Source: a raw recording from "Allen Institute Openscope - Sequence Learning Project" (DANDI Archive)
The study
Head-fixed mice on a running wheel passively watch three 2 s greyscale natural movie clips (A, B, C) while two-photon microscopy images four visual cortical areas at two depths each. Random-order sessions come before and after training with the fixed sequence A-B-C. The collection was made to ask whether cortical neurons come to predict a learned sequence, and whether this is common to several areas.

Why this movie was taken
It is one excerpt of many, not chosen for its content. Awake female mouse 703102 (143 days, Cux2-CreERT2;Camk2a-tTA;Ai93), lateromedial visual cortex (LM), 157 µm deep, repeats 99-109 of 500, 10 min into the session, four earlier training sessions on record. GCaMP6f in upper-layer excitatory neurons brightens when a cell fires. Left: fluorescence, fixed contrast. Right: dF/F against each pixel's median in this clip, 0% black to +61% white, more smoothed; flickering speckle is noise. Clip 0-59.32 s, 142 frames, about 0.42 s apart, each averaging 4 raw frames; 1.2 µm pixels. Clips run back to back: A starts at 4.8 s, B at 0.8 s, C at 2.8 s, each then every 6 s (an A also began at -1.2 s). Recorded running speed is 0 cm/s throughout. Motion-corrected by the authors; brief events are blurred and steady activity is hidden in dF/F.

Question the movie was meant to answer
Which cells change brightness, when, and does their activity bear any relation to the clips or their order?

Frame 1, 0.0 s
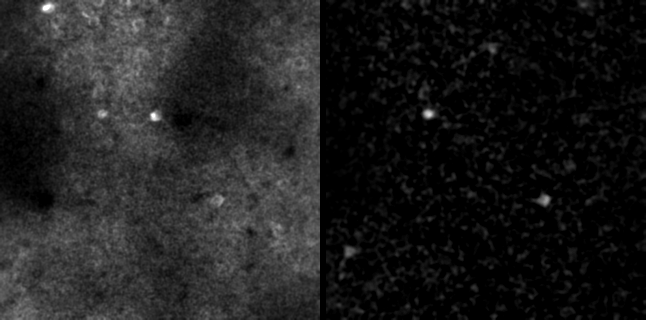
These are layer 2/3 excitatory neurons of area LM, a higher visual area that receives input from V1 and also recurrent and feedback input. When such a neuron spikes, calcium enters through voltage-gated channels and binds GCaMP6f. Fluorescence rises within tens of milliseconds and decays over several hundred, so each frame reports recent firing rather than single spikes. Several somata look like rings because GCaMP6f is largely kept out of the nucleus; the hazy background is probably dendrites and axons, and the dark patches are probably blood vessels and their shadows.

The experiment asks whether neurons in a mouse already exposed to A-B-C sequences respond to one clip, or come to anticipate the next. Since the order is fixed here, a response before a clip could equally be a late response to the one preceding it.

Clip A has been on for 1.2 s and the mouse is still. Activity is sparse, as is typical of layer 2/3: a small compact cell and a larger ring-shaped neuron stand clearly above their medians, with a weaker third near the field's edge. The compact cell's brighter neighbour is absent from dF/F, so it is near its own median, through either steady firing or high baseline fluorescence. One frame cannot tie any of this to A.

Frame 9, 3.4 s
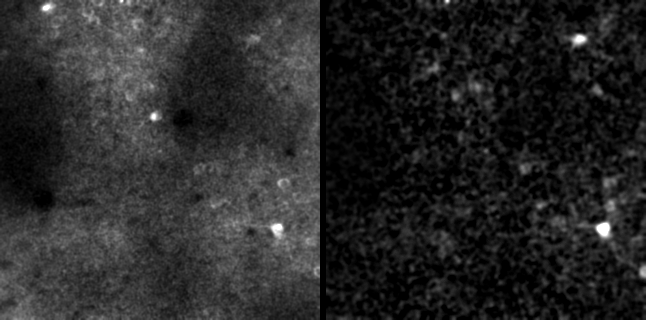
A group of layer 2/3 neurons fires together about 0.6 s into clip C, after sparse activity through B. A ring-shaped neuron is transiently active 0.5 s after B begins, while the neurons active during A have faded, the compact cell last. Late in B a small set follows: a cell at the top edge weakly at 1.3 s, then a far-edge soma clearly at 1.7 s with two fainter lower cells. Just after C starts the field is almost quiet, with one of these lower cells still weakly raised. By the current frame two somata are strongly bright, others at the edges rise, and several rings are weakly active.

The brightest neuron also shows thin processes, probably dendrites carrying calcium entry from back-propagating spikes, which suggests a burst. The surrounding neuropil signal rises by about 4%, as shared input would produce.

The timing fits a visual response to C's onset or early frames, since cortical latencies are well under 0.5 s. A late response to B or a spontaneous population event remains possible; running is excluded, but arousal is not. The next C, at 8.8 s, will test whether these same cells return.

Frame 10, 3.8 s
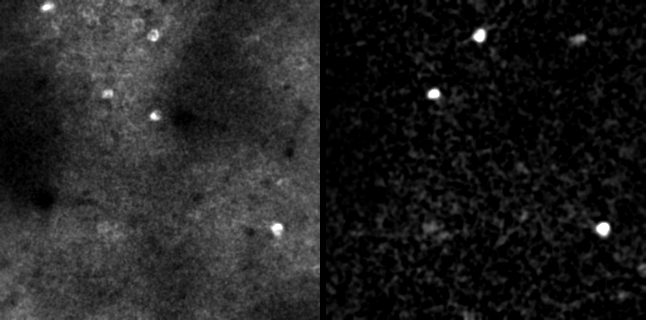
Different layer 2/3 neurons now take over the activity, 1.0 s into clip C. Two somata that were near their medians 0.4 s earlier are strongly active, and one shows a short, thin process, probably a dendrite. The upper neuron that had just fired falls to a weak signal, and most of the faint rings and the raised neuropil signal subside. That rapid fall suggests its firing was brief, with calcium being cleared and unbinding from GCaMP6f.

The brightest cell remains strongly active, probably through further spikes, although slow decay from a larger peak would look similar on the clipped dF/F scale.

This turnover suggests a sequence rather than one shared onset burst. In mouse visual cortex, neurons often fire at particular moments of a natural movie as features cross their receptive fields, so these cells may prefer different frames of C. Spontaneous sequential firing is equally possible until C repeats.

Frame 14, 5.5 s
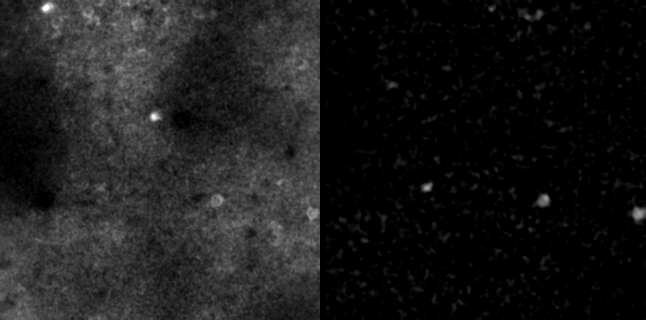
The burst of activity during C ends and the layer 2/3 network falls nearly silent before a few other neurons respond around A. A previously quiet soma joins at 4.2 s, 1.4 s into C, as the upper neuron and the brightest cell fade and the diffuse neuropil signal drops further. By 4.6 s all have returned close to their medians. These fast falls suggest brief firing that stopped, with calcium cleared over a few hundred milliseconds.

The lull falls just before A, so this repeat shows no obvious anticipatory ramp in these somata, although weak or single-spike activity could be missed. At about 5.0 s a different neuron rises, early enough to be an onset response, but frame averaging cannot exclude firing just before A. It is fading by 5.5 s, when a ring-shaped neuron and the far-edge soma become modestly active.

That ring-shaped neuron is the one active 1.2 s into the previous A, the first sign that a cell returns with its clip. The far-edge soma also fired late in B, so it is not exclusive to A. Different cells thus follow C and A, consistent with clip preference but resting on one repeat.

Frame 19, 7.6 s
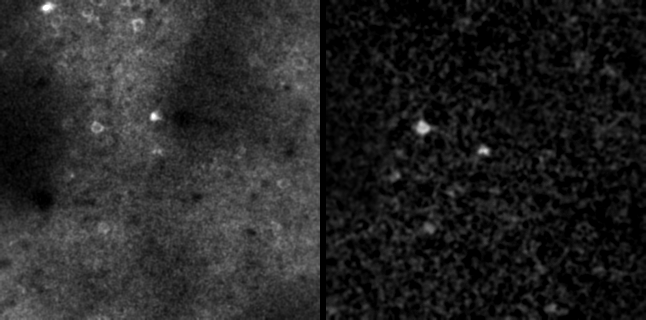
Layer 2/3 activity passes between different small groups of neurons as A gives way to B. The three somata active at 5.5 s have mostly faded by 5.9 s. At 6.3 s, 1.5 s into A, one compact neuron fires strongly, then returns near its median within one frame, suggesting a brief burst. It is the compact cell active 1.2-1.6 s into the previous A, so with the ring-shaped neuron, two cells have now returned in A.

Just before B, the somata are nearly silent, so again no clear anticipatory activity appears. A ring-shaped neuron is active about 0.4 s into B, then fades; it is not the ring that fired at this point in the previous B, so similar timing hides a change of cell. By 0.8 s, two other neurons are strongly active and a few weakly; one lies about 20 µm from the compact cell, so neighbours can have different timing.

The diffuse background also rises by about 4% early in B, as it did in the previous B, perhaps from shared input to neuropil, though small optical or blood-volume changes could contribute. Two presentations cannot separate clip tuning from chance firing.

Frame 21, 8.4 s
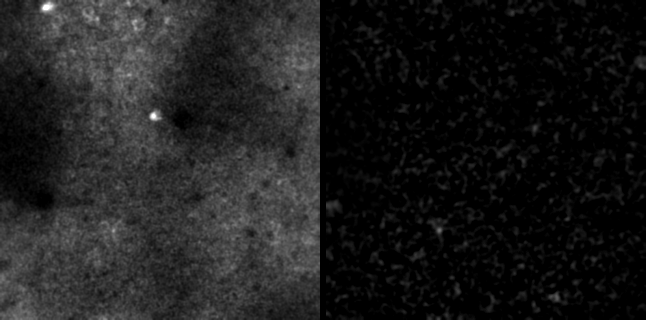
The layer 2/3 response during B ends one neuron at a time, and the network is nearly silent again 0.4 s before C. The ring-shaped neuron that was strongest 0.8 s into B falls almost to its median by 1.2 s. The second strong neuron, about 75 µm away, brightens over the same step, so it probably fired further spikes after the first had stopped, then disappears from dF/F by 1.6 s. Such a rapid loss fits a short burst ending and calcium being cleared. The top-edge cell is active at 1.2 s, within about 0.1 s of when it fired in the previous B, a first hint of repeatable B timing. A faint spot remains beside the lower soma that was fading.

The diffuse signal also drops, so its rise during B was transient. That fits shared synaptic input better than slow blood-volume change, although a small axial brain movement could dim rings and background together.

The somata are quiet at this point, whereas the far-edge soma fired 1.7 s into the previous B. Late-B firing is therefore variable, and weak predictive firing could still be missed.

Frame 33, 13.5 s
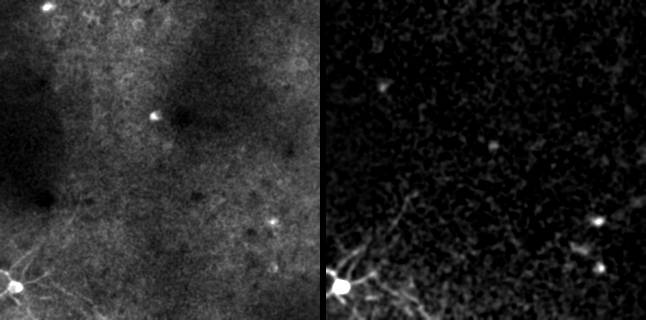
The layer 2/3 network now repeats part of its earlier order through C and A. A lower neuron saturates as B gives way to C; it was faintly active at the previous B-C boundary. At 0.5 s into C only four or so neurons are modestly active, without the dendrite-filled burst of the first C. At 0.9 s, however, the same two somata that took over 1.0 s into the first C fire strongly again. One still dominates at 1.3 s, when the soma that joined late in the first C returns more weakly.

About 0.1 s into A another neuron fires, beside a punctum that is probably a dendrite in cross-section. By 0.6 s the early-A neuron and the mid-A ring are both active, as in the previous A, and the far-edge soma saturates. By 1.8 s nearly all are near median, with no anticipatory ramp before B.

Now, 0.7 s into B, a neuron lights up through several dendrites, probably carrying back-propagating spikes from a burst that let in much calcium. No comparable burst occurred in the earlier Bs, so it looks more like trial-to-trial variability or spontaneous firing than reliable tuning.

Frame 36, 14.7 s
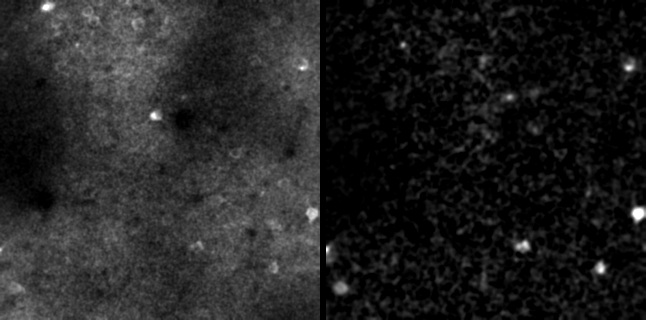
The bursting layer 2/3 neuron clears its calcium while a late-B group fires before C. Its dendrites lose most of their signal within 0.4 s, but its soma stays clipped in dF/F until 14.3 s and is still raised at 14.7 s. Thin dendrites probably clear calcium faster because they have more membrane per volume, so the burst had likely ended by about 13.9 s.

One of the two bright neurons across the field drops nearly to its median, while the other persists, probably through further spikes. The top-edge cell is active 1.1-1.5 s into B, as in both earlier Bs.

The far-edge soma is faintly raised 1.5 s into B, then very bright at 14.7 s, when several others appear. One is the lower neuron that saturated at the previous B-C boundary, and the far-edge soma fired late in the first B, so this late-B activity is recurring. Its rise precedes C, so it could reflect late-B content or anticipation. The bright step straddles C's onset given frame averaging, so the newly active cells could partly be onset responses.

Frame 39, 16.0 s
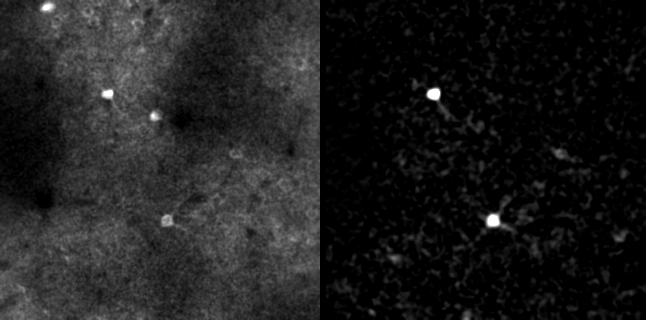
Layer 2/3 neurons fire in quick succession through C, each largely replacing the last, and the mid-C and late-C cells are the same as in the two earlier Cs. The far-edge neuron that was so bright at the B-C boundary is back near its median 0.3 s into C, so its firing was brief and did not outlast the transition. By then another neuron fills its dendrites, probably during a burst. Its dendrites empty by 0.8 s while its soma stays bright, and only a weak trace remains at 1.2 s, again fitting faster calcium clearance from thin processes.

The compact mid-C soma joins at 0.8 s, and by 1.2 s its process is visible too, so it probably kept spiking. A ring-shaped neuron with short dendrites lights up over that same step. The diffuse signal falls rather than rises, arguing against strong shared drive.

The compact soma began firing at 0.8-1.0 s in all three Cs and the ring followed at 1.2-1.4 s each time, although the ring was much weaker in the second. Such stable timing with variable strength suggests that features in C drive these cells, though the fixed order leaves position in the sequence as an alternative.

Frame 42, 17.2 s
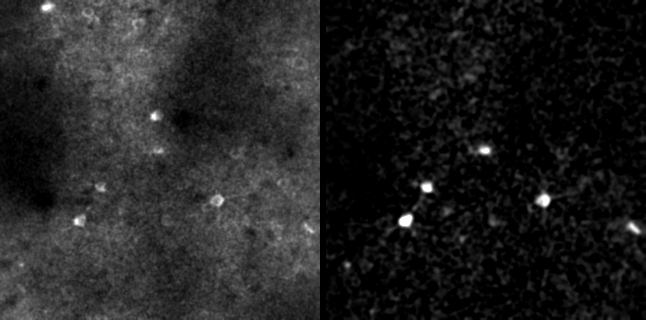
Layer 2/3 activity switches from the late-C neurons to a group of five as C gives way to A. The compact mid-C cell loses its process by 1.6 s into C, dims and is nearly gone 0.4 s into A. The ring-shaped late-C neuron outlasts it, with one dendrite still bright at 1.6 s, so it probably spiked longer before falling through the clip change. Another ring is modestly active at 1.6 s.

At A's onset several sites are faintly raised, including one of two neighbouring somata, a small compact cell and an elongated edge structure. By 0.4 s they are bright, joined by the second neighbour and by the mid-A ring with a thin process. A thin process, probably a neurite, also runs between the neighbours.

This near-synchronous rise fits an onset response. The first neighbour and the ring also fired early in both previous As, while the others are new or stronger now, so a repeating core gains extra members and strength. The faint signals at the onset fit a short visual latency blurred by frame averaging, although brief anticipation or late-C activity cannot be excluded.

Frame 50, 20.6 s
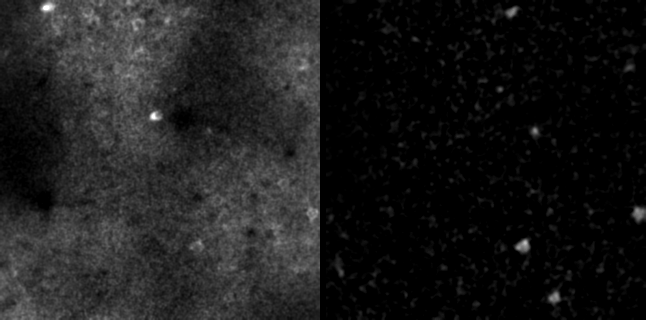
The late-B group returns before C, so its timing now looks repeatable. During A, the paired neighbours fade by 0.9 s while the mid-A ring saturates and fills its processes, probably through continued spiking, and the far-edge soma also fires strongly. At 1.3 s two more neurons are bright beside the ring. Four cells remain modestly active at 1.7 s; almost all reach their medians by B's onset, with no clear anticipation of B.

B then draws a strong response from one neuron at 0.6-1.0 s, the one that kept firing beside the dendrite-filled burst in the previous B. The top-edge cell is active from 1.0 s and peaks at 1.4 s, as it has at similar times in every B so far. By 1.8 s the far-edge soma is active again, with two lower neurons newly risen; the larger is the neuron seen at the earlier B-C boundaries.

These cells may prefer late-B features or anticipate C; fixed order cannot separate these. Frame averaging may also include C's onset. The far-edge soma has fired in several As too, so it is not tuned only to this transition.

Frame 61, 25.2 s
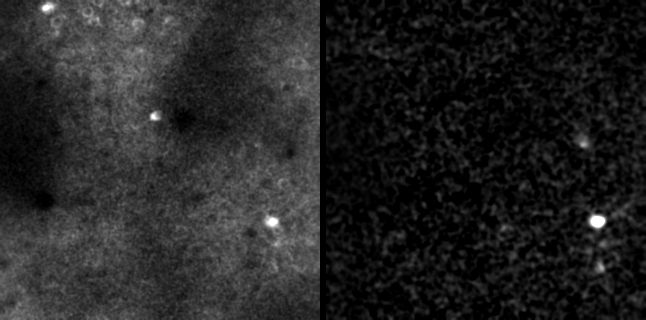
The layer 2/3 network repeats its order through C and A, ending in strong, brief bursts of single neurons. The boundary neuron peaks 0.2 s into C and then the late-B group falls silent. At 0.7 s only one faint cell remains, whereas the first C drove a dendrite-filled burst near this time, so that early-C response is unreliable. The compact mid-C soma saturates at 1.1 s and the late-C ring follows at 1.5 s, as in all earlier Cs. Another cell rises weakly with short processes at 1.9 s.

At 0.3 s into A the early-A neuron is strong. At 0.8 s the mid-A ring saturates and fills several dendrites, as in the previous A. It has now fired in every A seen, so a preferred moment in A is likely. By 1.6 s its dendrites have emptied and a late-A ring fires, as it did near the end of the previous A; that one is gone 0.4 s into B, when an early-B neuron saturates, the cell that fired 0.2 s into the B at 12.8 s.

The diffuse signal again rises early in B, perhaps shared input to neuropil. The resting rings are no sharper than usual, so a focal shift is unlikely.

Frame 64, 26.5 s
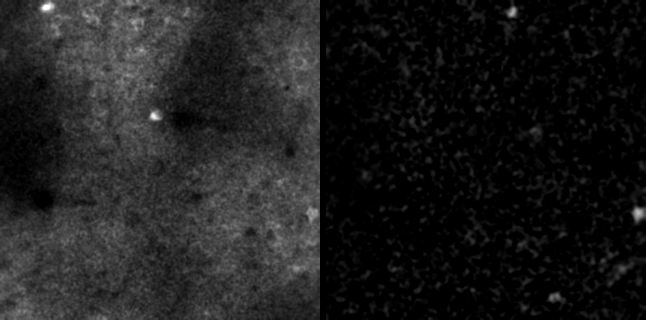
Late-B activity recurs, after a quick handover between two layer 2/3 neurons about 50 µm apart. The neuron saturated 0.4 s into B dims by 0.9 s, while the one below it goes from faint to saturated; both are near their medians by 1.3 s and 1.7 s respectively. Each therefore probably fired a short burst, one after the other. The second neuron has now fired at this point in three Bs running.

The top-edge cell appears at 0.9 s and remains active through 1.7 s, when the far-edge soma also rises, with a cell near the bottom and a faint elongated process, probably a dendrite. The top-edge cell has fired in all five Bs, always between about 0.9 and 1.8 s, while the far-edge soma has joined in four. Their order and timing make B content, or position in the sequence, a better explanation than chance. The far-edge soma is already clear just before C, too early for much of a visual response to it. Late-B features or anticipation of C could both explain this.

The diffuse signal falls back through B, as before.

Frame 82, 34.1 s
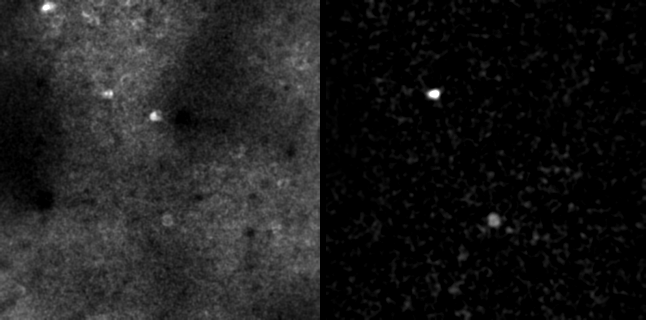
The compact mid-C soma fires again at its usual moment, saturating 1.0 s into one C and from 0.9 s into the next, while near its median between. It has now done so in six Cs running, which makes chance coincidence very unlikely and fits a preferred mid-C feature. Its fainter ring-shaped companion follows at 1.4 s, barely above its median, then more clearly at 1.3 s.

Between these events the A and B sequences also replay. The early-A neuron fires at 0.2 s, the mid-A ring at 0.6 s, and the late-A ring at 1.5 s with another cell. One early-B neuron is active 0.8 s into B. The diffuse signal is slightly raised at that point in B and lower at C's onset, as before.

Late in B the top-edge cell is active from 1.2 to 1.6 s and the bottom cell joins at 1.6 s; the far-edge soma is only faint. At both B-C boundaries the lower neuron saturates, probably too early to be driven by C alone. The late-B group is thus reliable in timing but variable in membership, and fits late-B content or anticipation of C.

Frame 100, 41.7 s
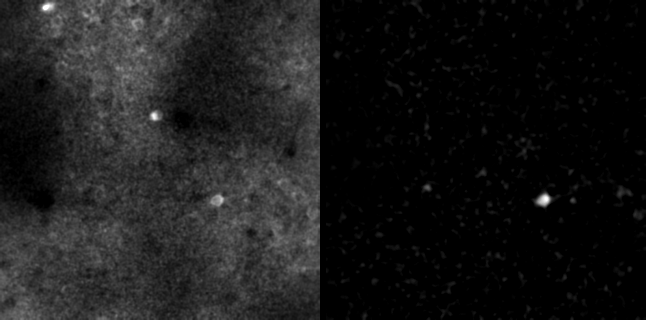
The layer 2/3 network replays the full sequence of cells, strong evidence that much of its firing follows the clips or their place in the cycle. The mid-C soma fires for the seventh C in a row, saturating 1.2 s in and dimming by 1.6 s, when its ring-shaped companion is active. Its lower signal at 1.6 s is therefore decay from that earlier peak.

In both As the early-A neuron leads at 0.4-0.5 s. The mid-A ring, about 140 µm away, is rising at 0.5 s and peaks at 1.0 s in the first, and is strong at 0.9 s in the second with a faint process that is probably a dendrite. By then the early-A neuron has nearly faded, so the two have a consistent order. Late in the first A a top ring and the late-A ring also fire.

In B the top-edge cell rises at 1.1-1.5 s, as before. The lower boundary neuron saturates as B gives way to C and stays saturated 0.3 s into C, as it has at this transition in earlier cycles. Preference for features in each clip fits, but fixed order cannot exclude sequence effects.

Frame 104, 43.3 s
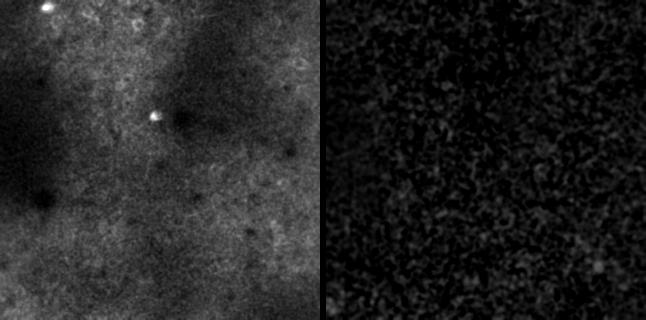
The layer 2/3 network hands activity from the mid-A ring to a late-A group, then falls silent as B begins. The mid-A ring loses its strong signal within 0.4 s, so its burst had probably ended by then. At 1.3 s into A, a cell near the top saturates along with a short stretch of process, probably a proximal dendrite. The late-A ring rises and is brighter at 1.7 s, suggesting continued spiking, just as another cell near the top edge joins, close to but distinct from the late-B top-edge cell. The compact cell seen late in the first two As persists weakly through both frames.

All are near their medians 0.1 s into B, again with no sustained anticipatory ramp. The late-A ring has now fired in the second half of six As running, so part of this group is repeatable while other members vary.

At 0.5 s into B no soma fires strongly, yet the diffuse signal is raised, as in earlier Bs. It recovers from a mid-A low and then climbs about 3% across B's onset, so most of the rise is tied to that transition. Summed input to neuropil is possible, but so are optical or blood-volume changes.

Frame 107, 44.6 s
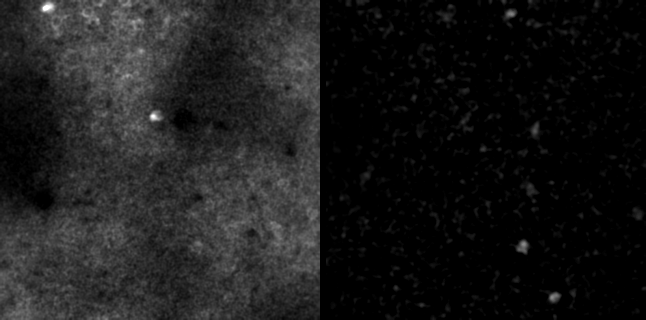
The late-B pattern returns: the top-edge layer 2/3 neuron fires first, then lower neurons join just before C. The top-edge cell rises sharply 1.4 s into B beside a smaller active spot, either another cell or a process. By 1.8 s it has dimmed and the spot is gone, while two lower somata have newly risen. A faint elongated structure, probably a dendrite, and a weak signal at the far edge appear over the same step. The top-edge cell has fired in all eight Bs, and the larger lower soma is the neuron seen at every B-C boundary. This late-B sequence is therefore well established in timing, with the edge soma its most variable member.

Reliable late-B features or anticipation of C could explain the lower cells; the top-edge cell fires too early to be driven by C, but the last frame may average across C's onset.

Earlier in B, one weak soma persists to 1.0 s and another rises briefly. The diffuse signal again falls through B, consistent with shared input waning, though a slow optical change remains possible.

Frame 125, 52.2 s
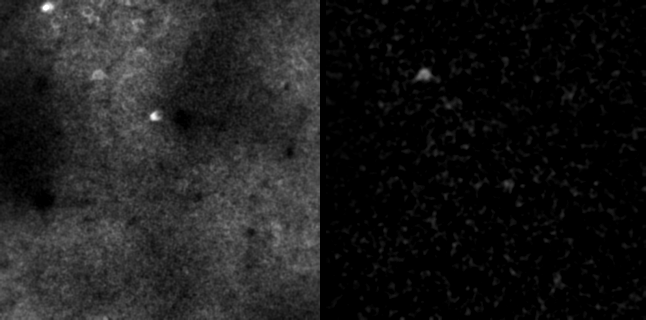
The layer 2/3 network changes its mid-C response, then fires a large late-A group before the boundary neuron returns. In the C at 44.8 s the mid-C soma stays silent after seven consecutive responses. Two other sites saturate at 1.1 s instead, and at 1.5 s the late-C ring saturates and fills its dendrites, one of its strongest bursts. Neither the soma nor the ring fires in the next C. Since other cells around the soma still respond, a lasting loss of focus is unlikely; altered gain or arousal could explain the lapse.

In A the early-A neuron fires at 0.3 s and the mid-A ring at 0.7-1.2 s, as before. At 1.6 s a compact soma and the late-A ring, with a short process that is probably a dendrite, both saturate while at least three others respond. All are near their medians 0.8 s into B. This fits late-A features or anticipation of B.

The boundary neuron is active again 0.1 s into C, probably too early for C to drive it, while its bottom partner is silent. The neuron now active 1.4 s into C also fired in late A, arguing against exclusive tuning to C.

The diffuse signal is already raised 0.3 s into A, so the rise is not specific to B.

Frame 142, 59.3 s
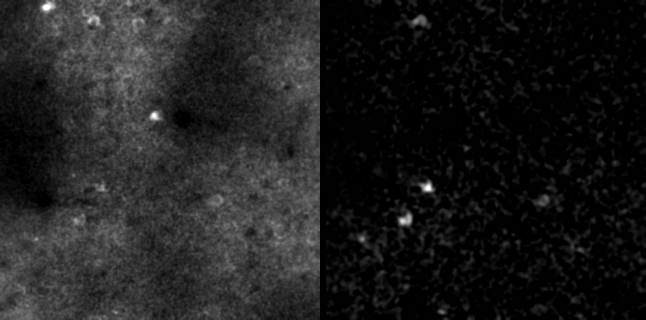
The layer 2/3 network runs through its sequence once more, ending with the early-A cells firing together. The early-A compact neuron and the mid-A ring across the field are both active 0.6 s into one A and again 0.5 s into the next, as they have been early in every A seen from its start. The compact cell is strong both times, while the ring falls from bright to faint. Their partners differ: a weaker lower cell joins only the first time, a neighbour and a top ring only the second. The top ring also saturates 1.5 s into the first A, so its timing is loose. Shared A features probably bias these cells, while each spike count varies between repeats.

By 1.9 s into A the somata are nearly silent. The diffuse signal rises 0.7 s into B, with one early-B cell active, and the top-edge cell follows at 1.2-1.6 s. The boundary neuron then saturates as B gives way to C, too early to be driven by C. In C the mid-C soma is silent for a third time running, while the late-C ring builds from weak at 1.3 s to saturated at 1.7 s with a dendrite visible.

Many cells therefore hold their moment in the cycle but vary in strength, and the fixed order leaves content and prediction unseparated.

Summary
Layer 2/3 excitatory neurons in LM combine visual, recurrent and feedback input and fire sparsely, with GCaMP6f reporting each brief burst for several hundred milliseconds. In this still mouse, activity passes through small groups of cells in an order that repeats every 6 s. The pattern of active cells correlates at about 0.4 with itself one cycle later and near zero at half-cycle lags. An early-A neuron leads (first at 5.0 s), then a mid-A ring (from 0.0 s) and a late-A ring. In B, early cells give way to a top-edge cell, then a lower boundary neuron as C approaches. In C, a compact soma (from 3.8 s) is followed by a ring. Strength varies: some bursts fill dendrites (13.5, 16.0, 46.3 s), and the dendrites often clear before their somata. The large early-C response at 3.4 s and the burst at 13.5 s did not return at full strength.

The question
Largely answered for the clips, partly for order. Many cells brighten at fixed moments of the cycle. The mid-A ring fires in all eleven As (weakly at 59.3 s), and the early-A neuron in all ten seen from their start. The boundary neuron fires at all ten B-C transitions (faintly the first time) and the top-edge cell in nine of ten Bs. The mid-C soma fires in seven Cs, then in none of the last three. Within this movie the fixed order leaves content and prediction unseparated.

A random-order recording of the same cells nine days earlier, with the mouse running, helps. There the boundary neuron fired at the end of all five Bs whether A, B or C followed, and not at the six Cs that followed another clip or grey. The mid-C soma fired in all eight Cs, the top-edge cell in all five Bs, and the mid-A ring in all seven As, weakly in one. Clip content is therefore enough to explain these cells' timing, including firing that looks anticipatory here. That session came early in training, so prediction learned later, or carried by response strength, remains open.

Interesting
1. Timing is far steadier than strength. The early-A neuron leads the mid-A ring in most As, yet the ring ranges from faint (59.3 s) to saturated with dendrites (17.7, 23.6 s). The mid-C soma drops out after 40.4 s although its neighbours still respond. Episodes stable in time but variable in gain across weeks are known for natural movies in V1 [PMC8397750]. Confidence is high in the pattern, low on the cause. Trial-by-trial strength across all 500 repeats, with pupil size, would test arousal or adaptation.

2. The diffuse signal follows the cycle too. It peaks about 2% above its median 0.4-0.8 s into B, with smaller rises at A's onset and early in C, and is low through most of A and late C. It scales with local brightness and is unrelated to ring sharpness, which argues against stray light or focus. It may be summed neuropil input, which can be more reliable than somata in V1 [PMC5519560]; blood volume could contribute. Confidence is high in the timing, moderate in the source. A calcium-insensitive fluorophore would help.

3. Two compact cells stay bright throughout. The central one barely changes, while the one at the field's edge shows a dF/F event at 37.4 s, so it is not simply silent. Both were also bright in recordings seven and nine days earlier, so they are probably not acutely dying. They may express much indicator, have high resting calcium or fire steadily. Confidence is high that they persist, low on why. Targeted electrical recording, or histology for nuclear filling, would help.

